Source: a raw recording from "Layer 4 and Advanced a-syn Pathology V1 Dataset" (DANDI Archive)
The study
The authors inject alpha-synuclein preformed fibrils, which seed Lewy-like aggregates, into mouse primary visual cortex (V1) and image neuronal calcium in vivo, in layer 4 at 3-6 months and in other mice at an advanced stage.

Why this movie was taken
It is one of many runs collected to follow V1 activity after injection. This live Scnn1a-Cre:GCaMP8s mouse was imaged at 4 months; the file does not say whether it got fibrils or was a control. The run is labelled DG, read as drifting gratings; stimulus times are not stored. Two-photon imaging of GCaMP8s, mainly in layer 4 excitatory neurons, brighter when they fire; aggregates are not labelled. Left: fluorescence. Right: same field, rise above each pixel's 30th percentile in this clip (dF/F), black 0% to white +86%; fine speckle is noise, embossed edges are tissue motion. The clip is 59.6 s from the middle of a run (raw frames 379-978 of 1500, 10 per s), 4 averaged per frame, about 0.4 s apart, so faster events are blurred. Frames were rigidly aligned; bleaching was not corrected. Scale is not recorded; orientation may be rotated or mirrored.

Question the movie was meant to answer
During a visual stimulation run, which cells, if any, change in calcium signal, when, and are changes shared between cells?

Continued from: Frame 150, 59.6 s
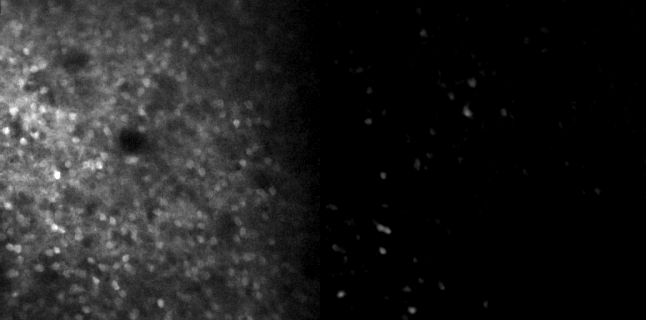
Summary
Layer 4 excitatory neurons in V1 receive thalamic visual input. Spiking lets calcium in and brightens GCaMP8s, and the signal falls as calcium is cleared. Here a sparse ensemble kept turning over, with scattered somata active while most of their neighbours stayed quiet.

A bright local group active at 0.0 s faded by 3.2 s. Well-separated neurons then rose by 4.0 s and 8.4 s, and some stayed bright for seconds; one was still strong at 11.2 s, fell to about 40% by 13.2 s and partly recovered by 14.0 s, probably as firing slowed and resumed. Dense-tissue cells led around 16.8–18.0 s and from 25.6 s, a silent margin cell burst at 28.0–28.4 s, and small groups formed near one margin at 28.0 and 40.4–41.2 s. Two neurons jumped at 43.6 s and a touching pair at 44.0 s, joined by others through 44.8 s before the ensemble waned. A local trio was active at 56.8–58.0 s. Diffuse haze rose and fell repeatedly, with lows mostly about 4 s apart. The deepest, at 47.2–48.4 s, dimmed everything by about a sixth while cells stayed sharp, so it was not a simple focus shift.

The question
The movie answers this partly. Many individual somata clearly change, and the strongest also brighten in raw fluorescence, as at 11.2, 25.6 and 43.6 s. Some onsets are shared within one or two frames: three distant cells by 4.0 s, two at 43.6 s, the touching pair at 44.0 s and the trio by 56.8 s. Durations often differ, and opposite changes (30.0 s) argue against one field-wide cause for the somata.

A 4 s rhythm is also shared. About 19% of detected somata fluctuate at it, with different timing within the cycle; one peaked at 7.2, 11.2, 15.2 and 19.6 s. The same rhythm appears in 9–30% of somata in three other grating runs but in under 2% in two spontaneous runs. It is therefore probably the grating trial cycle, though without stimulus times no cell can be given a preferred grating. The diffuse part is less certain, because motion, blood absorption or screen light could contribute. Mean fluorescence fell about 10% over the minute, so early haze is overstated, and 0.4 s frames hide firing order. No change can be tied to pathology.

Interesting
Neurons that rise together often fade separately, as the touching pair did after 44.0 s. They may share input but differ in tuning, adaptation or inhibition. I am fairly confident of the pattern, not the cause. Averaging full-rate traces over the 4 s cycle, then by grating direction, would test it.

Some somata stay bright for seconds, longer than GCaMP8s normally takes to clear after a few spikes, and across more than one 4 s cycle; some dip and recover (11.2–14.0 s). Sustained spiking is likely, but slow calcium handling in unhealthy cells is possible. Targeted electrical recording during imaging would separate these; comparing fibril-injected and control mice would show any link to pathology.

Touching or neighbouring cells sometimes activate together (44.0, 56.8 s). Tuning in mouse V1 is largely scattered but weakly clustered over short distances in layer 2/3 (PMC4974656). Shared thalamic input, local excitation or neuropil contamination could explain it; confidence is low, from single episodes. Neuropil-corrected correlations against distance, compared with shuffled cell positions, would test for clustering, and single-cell photostimulation would test for local excitation.

